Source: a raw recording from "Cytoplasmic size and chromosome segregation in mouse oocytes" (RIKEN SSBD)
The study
The authors make the cytoplasm of mouse oocytes artificially smaller or larger (about half or double), film them in meiosis I alongside controls, and test whether cytoplasmic size affects the spindle and chromosome segregation.

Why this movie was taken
It is one of many recordings made to compare meiosis I between oocytes of different cytoplasmic size. Whether this oocyte is halved, doubled or a control was not recorded, nor was the stage at the first frame. Left panel: confocal fluorescence, maximum projection of 11 planes 4 µm apart. Green (EGFP channel) is probably spindle microtubules and magenta (mCherry channel) probably chromosomes; both are inferred, as the archive names no markers. Right panel: transmitted light, middle plane only. 199 frames, about 5.04 min apart, 0 to 998.3 min; 26 are missing and black. The field is 53 µm (0.119 µm per pixel), so the whole oocyte may not be visible. Jumps of the whole field are probably the microscope re-centring. Images are smoothed, with one fixed contrast per channel and no bleaching correction. It was not chosen for what it shows.

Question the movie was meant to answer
How do the green and magenta signals change in arrangement and position during meiosis I, and when, if at all, do the chromosomes separate?

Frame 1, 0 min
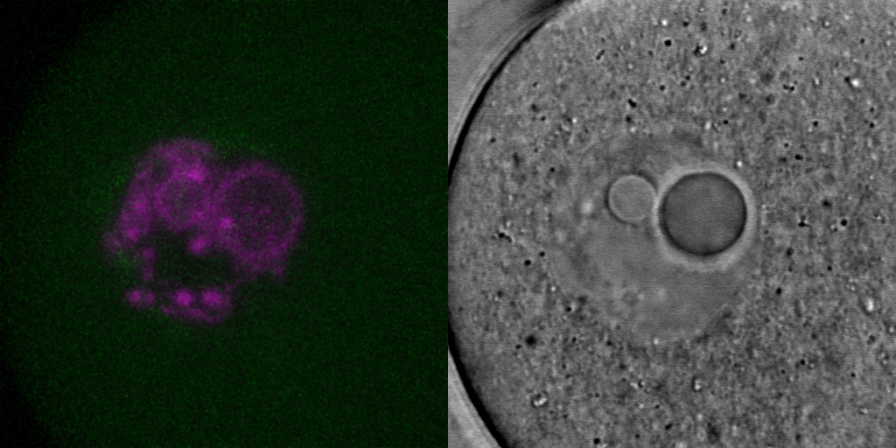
This is a fully grown mouse oocyte about to go through, or just entering, meiosis I. Its 20 bivalents, pairs of homologous chromosomes held together by crossovers and cohesion, stay arrested in prophase inside a large nucleus, the germinal vesicle. When CDK1 activity rises, the envelope breaks down. Mouse oocytes lack centrioles, so many acentriolar microtubule-organising centres then build a spindle around the chromosomes over several hours. The spindle normally moves to the cortex, where homologues separate and one set leaves in a small polar body. Changing the cytoplasmic volume tests whether the supply or dilution of cytoplasmic factors alters spindle size, alignment and the checkpoint that delays anaphase.

Here the oocyte still has its germinal vesicle, a smooth, organelle-poor region about 24 µm across holding one large and one small nucleolus. Its border is indistinct, so I cannot tell whether the envelope is fully intact or starting to fail. The probable chromatin marker coats both nucleoli, as in the surrounded-nucleolus state typical of competent oocytes, and forms separate clumps near the nuclear edge, probably condensing chromatin or chromocentres. The presumed microtubule marker is diffuse in the cytoplasm, with at most faint enrichment beside the nucleus, so no spindle exists yet.

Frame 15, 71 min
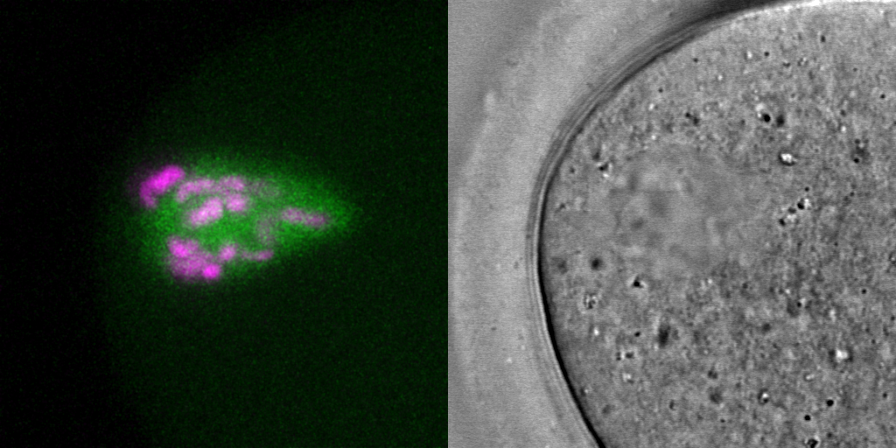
The oocyte has left prophase arrest and begun building its meiosis I spindle. The nucleus and both nucleoli are still present at 15 min but gone by 25 min, so the envelope probably failed in that window, as CDK1 activity rose and disassembled lamina and nucleoli. Chromatin released from the nucleolar surfaces condensed into threads, then by 45 min into a compact cluster of thick bodies, presumably bivalents.

Microtubule signal was only faint around them at 45 min, then rose strongly by 61 min, consistent with chromatin-driven (Ran-GTP) and MTOC nucleation. By 71 min the microtubules form a wedge about 25 µm long, focused toward the cell interior and broad toward the nearby cortex. The bivalents spread along it, with one clump at the broad end beyond the densest microtubules. This is unaligned prometaphase: a second focused pole is not evident, and the spreading is probably chromosomes carried along by the growing array, not anaphase.

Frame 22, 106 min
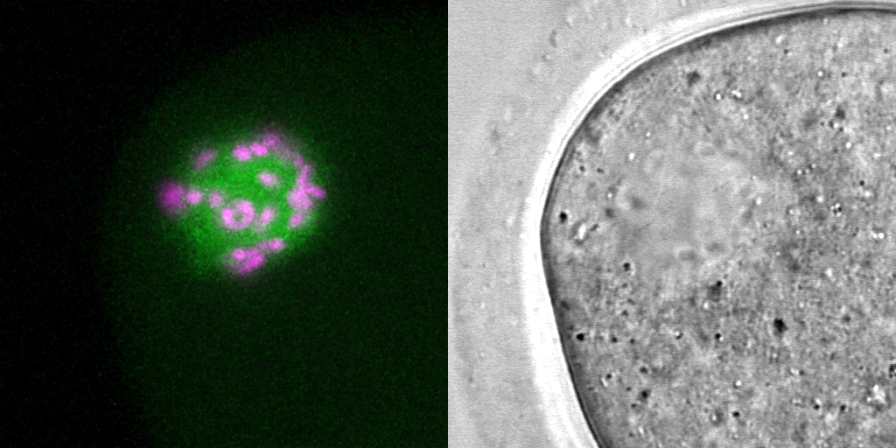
The oocyte has pulled its wedge-shaped array into a compact microtubule ball. The interior-pointing tip, still present at 76 min, is gone by 91 min, so it was a transient extension rather than a lasting spindle pole, although rotation toward the viewing axis could add to the rounding. By 106 min the presumed microtubules are densest inside a mass roughly 15–20 µm across, with no clear bipolar axis.

The bivalents become more distinct, and many now lie around the edge of the ball, with others over its middle that may sit on its near or far surface. One ring-shaped body could be a ring bivalent with two crossovers, or a small cluster. In other mouse oocytes, chromosomes move outward onto such a ball before forming a belt around it as the spindle elongates. Kinesin-like motors on chromosome arms and microtubule growth probably drive this here. One clump remains outside on the cortical side. This is still prometaphase I: the bivalents are spread out, with no sign of homologues separating.

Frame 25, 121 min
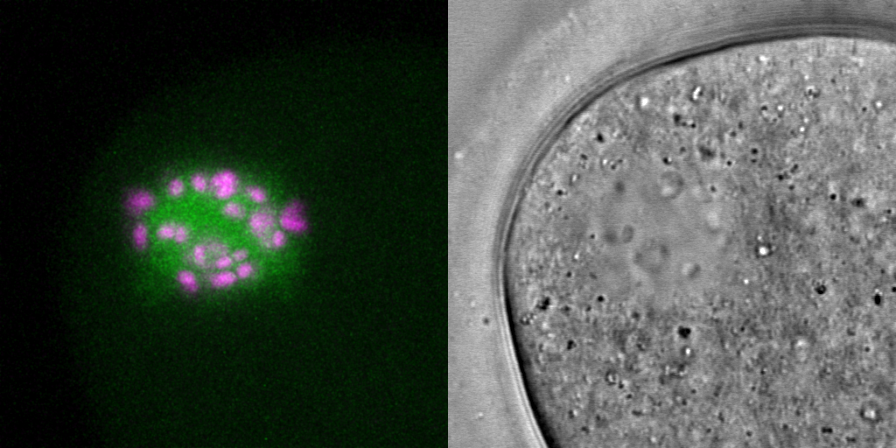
The bivalents are becoming individually resolved and are rearranging around the microtubule ball, still in prometaphase I. The clump that lagged on the cortical side stretches along the ball's edge by 111 min and resolves into two bodies by 121 min, so it is probably being incorporated as microtubules capture it. Many bodies now outline an oval about 22 by 15 µm, longer and flatter than at 106 min, with a few over its middle. This could be an early chromosome belt seen obliquely, or bivalents still scattered over a flattening ball; the projection cannot decide. The interior-side clump now protrudes, so alignment is incomplete.

The ring-shaped body is clear in the chromatin signal to 116 min, then faint there at 121 min. It is nevertheless a closed ring at the same place in transmitted light at 121 min, so it has probably changed depth rather than come apart.

Presumed microtubules remain without focused poles, though faint signal extends beyond the chromosomes. The array has kept its position relative to the cortex, so neither spindle migration nor homologue separation has begun.

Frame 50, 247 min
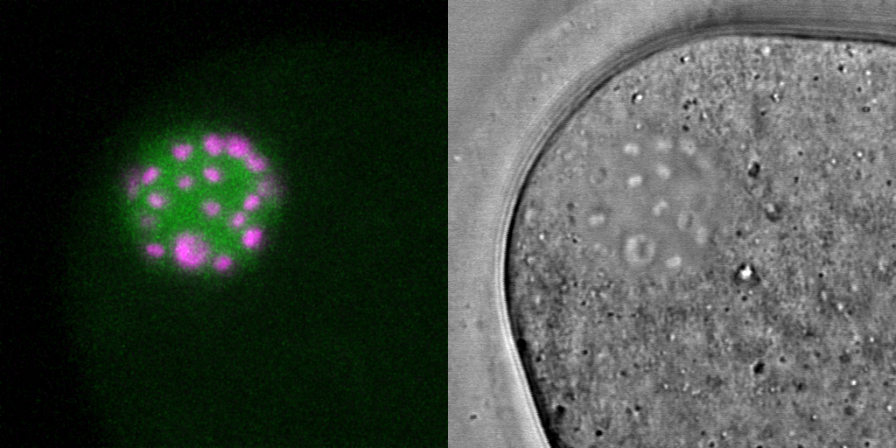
The oocyte is drawing its bivalents into a more even array around the microtubules, still without homologue separation. The interior-side clump resolves into a V-shaped body that lies well outside at 131–151 min and sits at the rim by 161–182 min, so it was probably captured late; it stays peripheral and often blurred. The long oval has become a rounder field about 18 µm across by 247 min, with separate bodies over both its rim and middle and reaching the edge of the microtubule signal.

Many bodies have similar contrast in transmitted light at 247 min, which would fit a loose plate seen face-on. At 212–227 min, however, some are bright while others are dark in the same frame, which means they lie at different depths. Bivalents spread over a ball therefore remain at least as likely, and bipolarity is unproven.

The ring about 4 µm wide is the same one seen earlier: its chromatin fades and returns at 131–136 min and again from 151 min, close to its last position. It then holds its place at the rim, so it is a stable unit, either a ring bivalent or a tight cluster. The array's centre has moved about 2 µm toward the nearby cortex.

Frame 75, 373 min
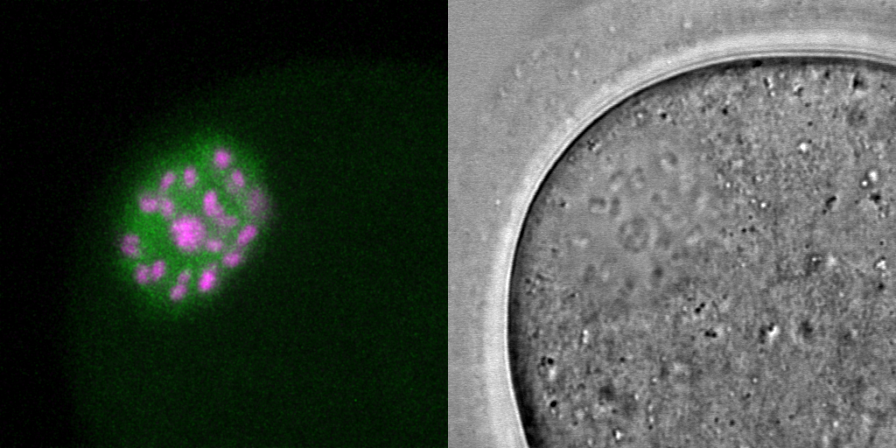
The oocyte remains in meiosis I without visible anaphase, about six hours after nuclear envelope breakdown, but its bivalents are still changing places and beginning to gather. The ring-shaped body moves from the rim at 247 min to near the middle by 333–353 min, while other bodies come to lie beyond it. That weakens any reading of a settled plate seen face-on. Either bivalents are shifting past one another as motors and unstable kinetochore attachments reposition them, or the array is rolling or tilting in depth.

The chromosome field becomes oval mainly by narrowing, from about 18 to 14–15 µm across by 333–373 min while its long dimension hardly changes. The presumed microtubules narrow from about 17.5 to 16 µm and, by 373 min, lengthen from about 19 to nearly 22 µm, so they now extend beyond the chromosomes at both ends. In other mouse oocytes, KIF11 slides antiparallel microtubules to stretch a spherical spindle into a bipolar one (PMC12457643); this may be its beginning, though tilt could contribute and no focused poles appear.

One blurred body stays on the interior side throughout, probably at another depth. Several bodies look two-lobed, plausibly homologues under tension or overlapping neighbours, but no two sets are separating. The array stays at a similar distance from the nearby cortex.

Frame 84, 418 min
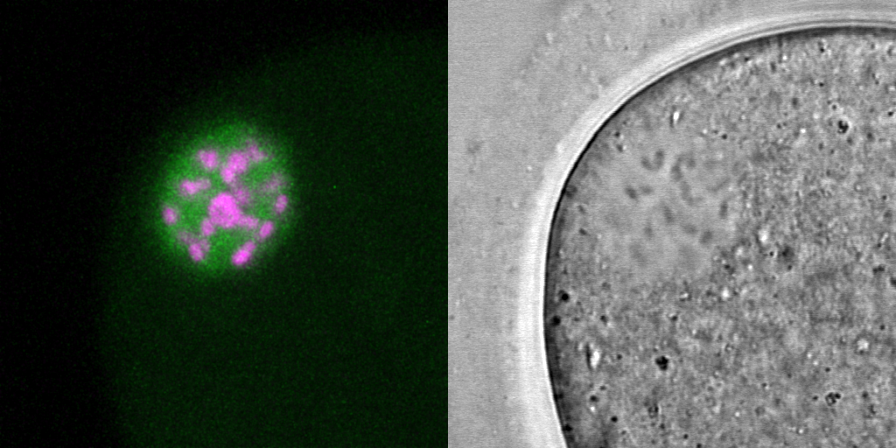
The oocyte is still in meiosis I without visible anaphase, and its spindle region is being reshaped rather than divided. The oval of 373 min becomes a rounder field by 418 min: the bivalents draw in from about 19 by 14.5 µm to 16 by 13 µm, and the presumed microtubule array shortens from nearly 22 to about 19 µm while staying about 16 µm wide. Around 403 min several bivalents line up in a row on one side, with a cap of microtubule signal beyond them, but by 418 min both have largely gone.

The chromosome field shrinks in both dimensions, which tilting of a fixed array would not readily produce, so part of the change is probably real gathering of the bivalents by motors and microtubule crosslinking. The shorter array may be the same spindle tipping toward end-on.

The ring-shaped body is recognisable in transmitted light until about 398 min, distorted at 403–408 min and not evident by 418 min, while a bright body keeps a similar central place in the projection. A focus shift or a change in its depth could explain this. Some bodies now overlap. The array stays at a nearly constant distance from the nearby cortex, so no lateral migration is evident in this interval.

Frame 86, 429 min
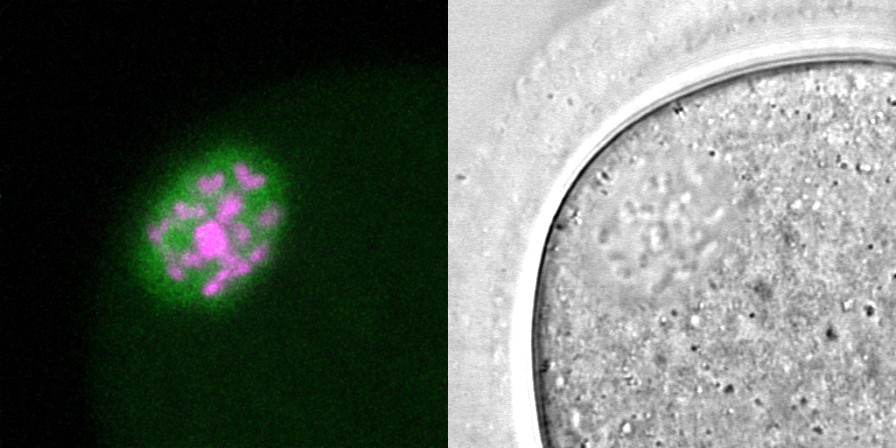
The oocyte holds its bivalents in much the same arrangement over these ten minutes, so it is still in prometaphase or metaphase I with no anaphase. Its probable spindle changes outline much faster: the nearly round array of 418 min, about 19 µm long, is oval again by 424–429 min, about 21 by 16 µm, with microtubule signal beyond the bivalents. Growth or loss of this size within five minutes while the chromosomes keep their places is less likely than a spindle rocking in and out of the view, so the rounding at 418 min was probably brief and due to tilt.

Most bodies keep their neighbours as the whole field shifts. Small local turns, such as a body on the far side from the central cluster that now reads as a V with two lobes, fit bivalents swivelling on dynamic microtubules, or two neighbours partly overlapping. The large central body loosens at 424 min, then looks compact and bright at 429 min, probably overlapping bivalents sampled differently in depth rather than real fusion.

The chromosomes turn from dark to partly bright in transmitted light, showing that the focal plane moved, so the ring's absence there may be only a focus effect. Microtubules still lack focused poles, and any approach to the cortex is about a micrometre, too small to call migration.

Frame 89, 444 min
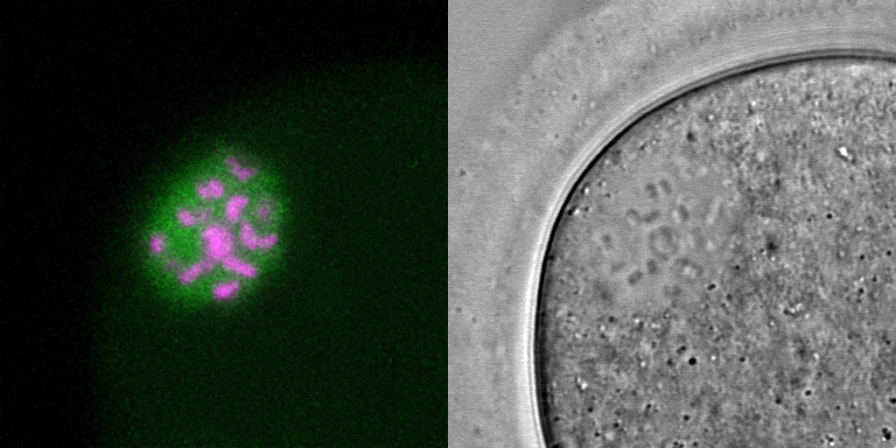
The oocyte is still in meiosis I without visible anaphase, about seven hours after nuclear envelope breakdown. Its bivalents stay spread over a similar field and mostly keep their neighbours, including the V-shaped body at the far edge, so they seem held in a common microtubule array while turning locally. One two-lobed body looks rounder at 439 min and two-lobed again by 444 min, which fits a bivalent wobbling rather than homologues parting. Toward the interior, bodies that were separate at 434 min are rearranged into an L-shape with a dim neighbour, probably through swivelling and overlap in depth.

The ring is visible again near the middle in transmitted light at 434 and 444 min, about 4 µm wide and matching the bright central body. Its earlier disappearance was therefore probably a focus effect, not the array rolling, and the ring seems to have endured as one unit.

Presumed microtubules fill the gaps between bivalents and still extend toward the cortex, without focused poles or clear migration. An end-on spindle remains plausible.

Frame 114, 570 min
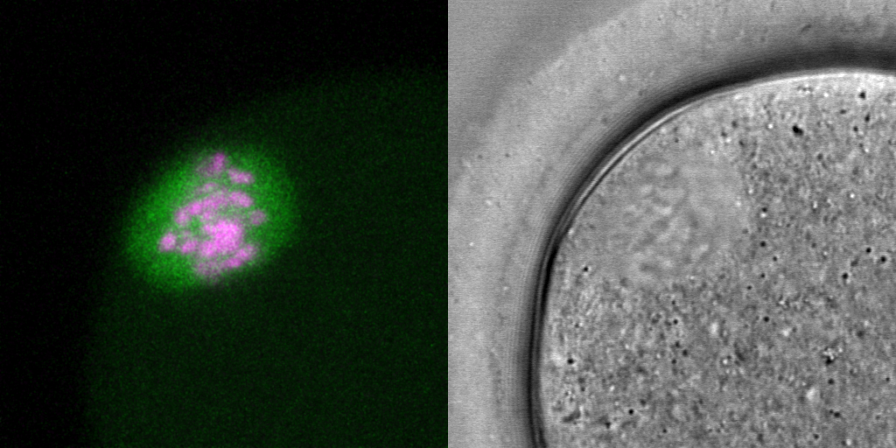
The oocyte now has much better evidence of a bipolar meiosis I spindle with its bivalents gathered near the middle, still before anaphase about nine hours after envelope breakdown. By 449–464 min the presumed microtubules form an oval about 22 by 15 µm, while the chromosome field along that axis falls from about 14.5 µm at 444 min to 10–12 µm at 464–494 min. Signal therefore extends well beyond the bivalents on both sides. This continues a slow trend: since about 250 min the array has lengthened and narrowed while the chromosomes have closed in, as expected if microtubule sliding makes the spindle bipolar and bivalents congress. In other mouse oocytes KIF11 drives that elongation (PMC12457643).

Faster changes are superimposed. The array is rounder again at 529 min, with many separate, partly two-lobed bodies, then oval at 550 and 570 min, so the spindle probably also rocks between more end-on and oblique views.

In the oblique views several slender bivalents lie roughly along the long axis, as expected if their homologues are pulled toward opposite poles. The belt is still loose, and the bright central body persists. The long axis runs roughly parallel to the nearby cortex. The array's centre is now about 10 µm from it in the middle plane, against about 17 µm near 120 min. This gradual approach over many hours resembles the slow actin-driven migration known from other mouse oocytes (PMC6959240), though the movie does not show its cause.

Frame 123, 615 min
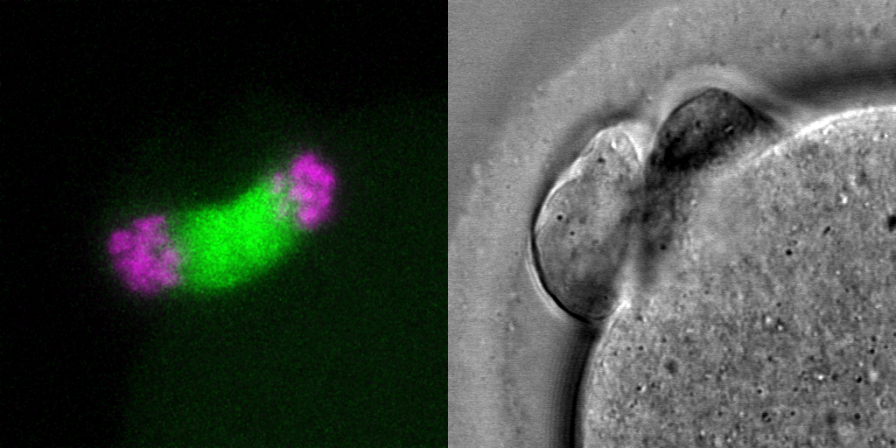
The oocyte has entered anaphase I and is beginning to extrude a polar body, 9.5 to 10 hours after envelope breakdown. Bivalents remain spread through the oval spindle until 600 min, though they look finer and less clumped then. By 605 min two sets are about 13 µm apart, and by 615 min about 20 µm. APC/C has presumably triggered securin and cyclin B destruction, letting separase cut arm cohesin. No chromosome is clearly left mid-spindle, but exact segregation cannot be counted.

The separation axis follows the earlier oval, confirming a bipolar spindle lying roughly along the cortex. Presumed microtubules are still spread around both sets at 605 min, then concentrate between them by 615 min, nearly doubling in brightness, as expected for a central spindle assembling by antiparallel bundling.

Two cortical bulges are already present at 605 min and enlarge by 615 min, when one contains a set and the other lies beside the second. Similar paired bulges form over both sets in mouse anaphase II, where the spindle also starts parallel to the cortex and Ran/Cdc42 polarises cortical actomyosin (PMC8448345); both sets may be driving protrusion here too. The cleft between the bulges probably bends the midzone as a contractile furrow ingresses; cytokinesis is not yet visibly complete.

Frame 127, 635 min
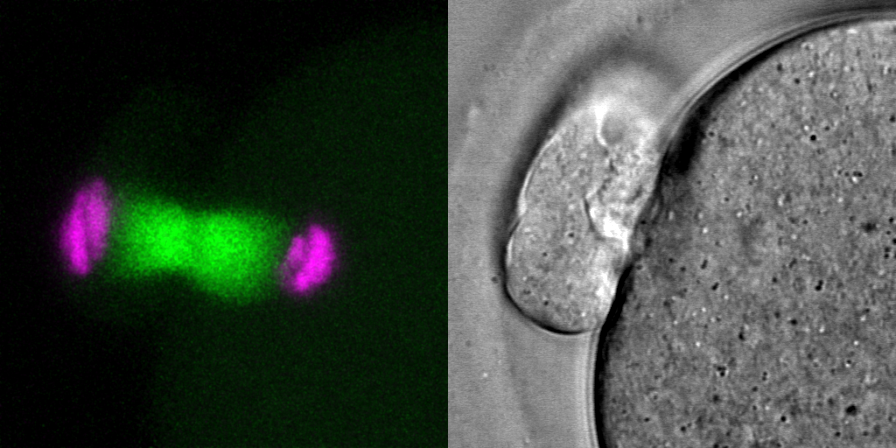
The oocyte is moving from anaphase I into cytokinesis, turning its spindle so that one homologue set goes into the polar body and the other stays inside. The sets separate from about 20 to 27 µm, mostly after 620 min, probably as midzone motors slide antiparallel microtubules apart. The second cortical bulge broadens by 625 min and is gone by 635 min, with its set now deep beneath a smooth oocyte edge. It is absent from the cytoplasmic outline across the imaged depth as well as from the middle plane, so it was probably resorbed rather than merely lost from focus.

The spindle axis swings by roughly 30° and now crosses the cortex steeply. In mouse anaphase II, furrow contraction combined with cortical attraction of both sets makes the parallel arrangement unstable; the spindle rotates and the bulge over the internalised set collapses (PMC8448345). The same competition could explain this turn in meiosis I.

The midzone straightens and gains a waist at the junction between bulge and oocyte, consistent with an ingressing furrow, but microtubules still bridge it, so abscission is not evident. Both chromosome sets look like flatter plates, through compaction or a more edge-on view, with no obvious laggard.

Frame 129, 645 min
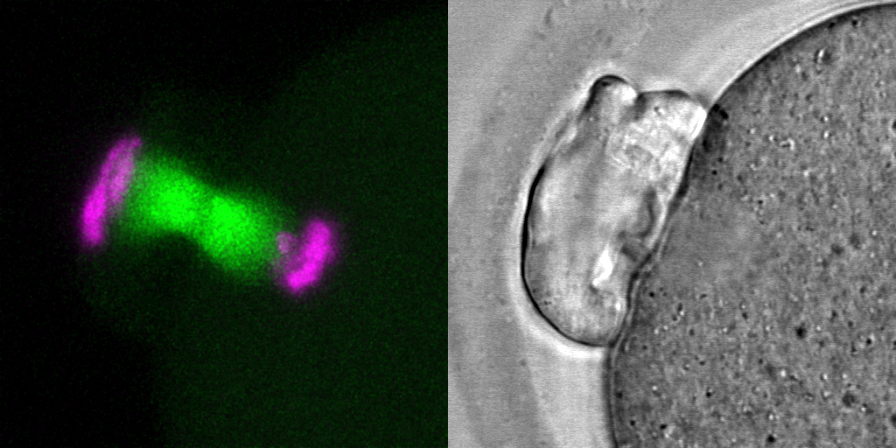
The oocyte is continuing cytokinesis, bringing its anaphase spindle almost perpendicular to the cortex. Most of a further 10° turn is complete by 640 min, leaving one homologue set in the polar body and the other about 10 µm inside the oocyte. The sets move slightly closer, from about 27 to 25 µm, so anaphase elongation has paused. Midzone sliding may have ended, or slight tilting may foreshorten the spindle.

The spindle waist coincides with the boundary between polar body and oocyte and narrows slightly, as expected if a contractile ring is squeezing the microtubules. A thin dim line crosses it; in other cells, a dense antiparallel overlap can exclude tubulin markers, so this may be an early midbody. Microtubules still bridge the boundary, so abscission is not evident.

The polar-body set forms a longer, thinner plate, probably seen more edge-on. A small, dim chromosome body projects midzone-ward from the oocyte set, perhaps a trailing chromosome or just an arm.

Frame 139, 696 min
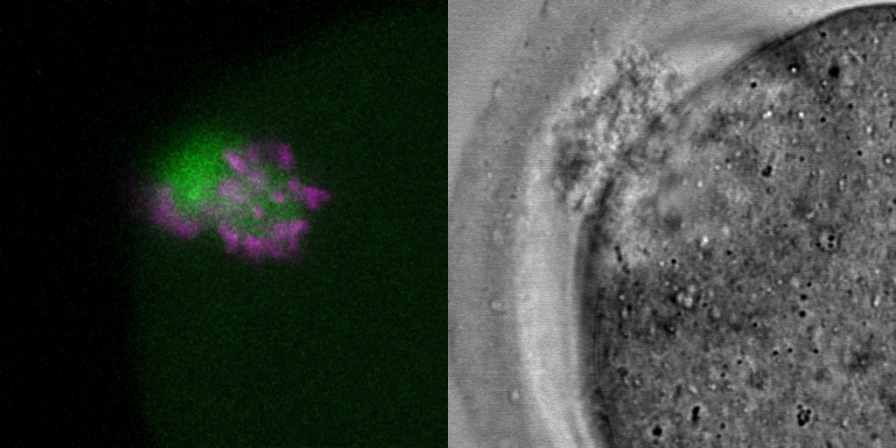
The oocyte finishes most of cytokinesis and appears to be starting to build its meiosis II spindle. The microtubule waist narrows progressively until 681–686 min, leaving a small bright knot just on the oocyte side, as expected when a contractile ring squeezes the midzone into a midbody. By 696 min the knot and bridge are no longer evident, either disassembled or hidden along the viewing axis, so abscission is unproven.

The sets' projected distance falls from about 25 to 8 µm. The polar body also blurs and overlaps the oocyte, so the axis has probably tilted; some real shortening is possible. Tilt also explains how each plate opens into a ring or arc around microtubules. The projection I called a possible trailing chromosome was probably just the far side of such a ring.

By 696 min, separate short chromosomes spread over about 13 µm among weak microtubules. They are probably dyads entering prometaphase II, which in mouse oocytes follows without nuclear reformation as CDK1 activity rises again, although some may be overlapping polar-body chromosomes.

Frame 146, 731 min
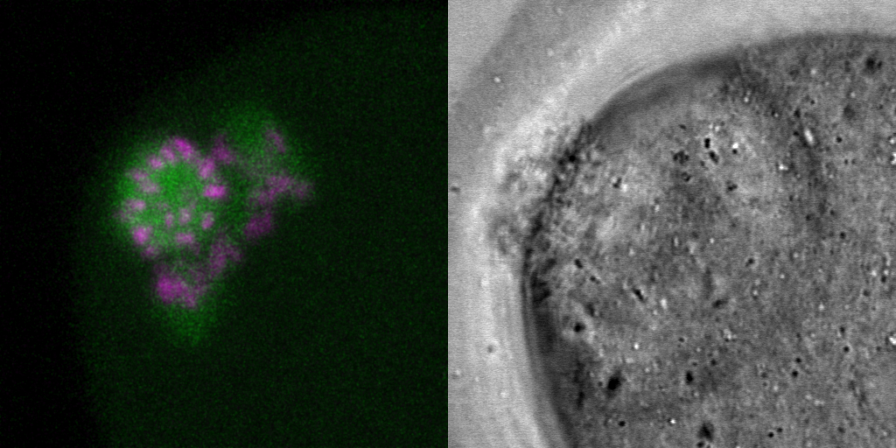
The two homologue sets now behave as separate units, each condensed and associated with microtubules, as expected when cells pass into meiosis II without rebuilding nuclei. The ring of short chromosomes present at 696 min tightens by 716–721 min into a round rosette, about 12 µm wide, with microtubules in its middle. By 731 min it shows roughly 15–20 bodies, a plausible full set of dyads around a spindle viewed end-on.

The second set is a compact plate about 7 µm long at 716 min, then reads as a loose arc about 20 µm long by 731 min, with microtubules beyond both ends. Prometaphase dispersal on a new array is possible, but its dim, blurred look suggests another depth, so tilting may contribute.

The line joining the sets turns by about 80° before 716 min, probably through rolling or polar-body movement. A curved boundary also shows through the oocyte in transmitted light by 731 min, enclosing both sets, and is probably the edge of a polar body lying above or below. That overlap would explain why both sets project inside the oocyte outline. The rosette follows on from the oocyte-side ring, but assignment of the sets remains uncertain in projection, and abscission is unproven.

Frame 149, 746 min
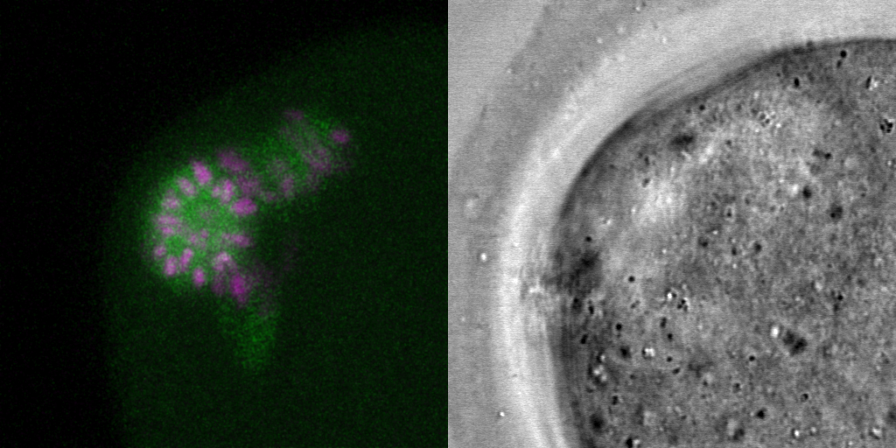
Both homologue sets continue to behave as separate meiosis II-like units, with no sign of sister chromatids separating. The rosette stays about 12–15 µm across and keeps its place beside the cortex. By 746 min its roughly 20 bodies are better resolved, many pointing toward the microtubule-rich centre. This fits dyads held around an end-on spindle, with arms pushed outward.

The second array is reshaping faster. The loose arc opens between 731 and 741 min as distinct bodies surround one microtubule patch. By 746 min this patch is an elongated arm with faint streaks between chromosomes, probably spindle fibres. The chromosomes linking it to the other end have nearly vanished, leaving a mostly chromosome-free microtubule tail. Chromosomes may be gathering on one side of a growing, still disordered spindle, or moving behind the rosette as the array tilts.

The granular patch outside the oocyte edge shrinks by 746 min, probably polar body surface or cortex leaving focus, so abscission and the sets' identities remain unresolved.

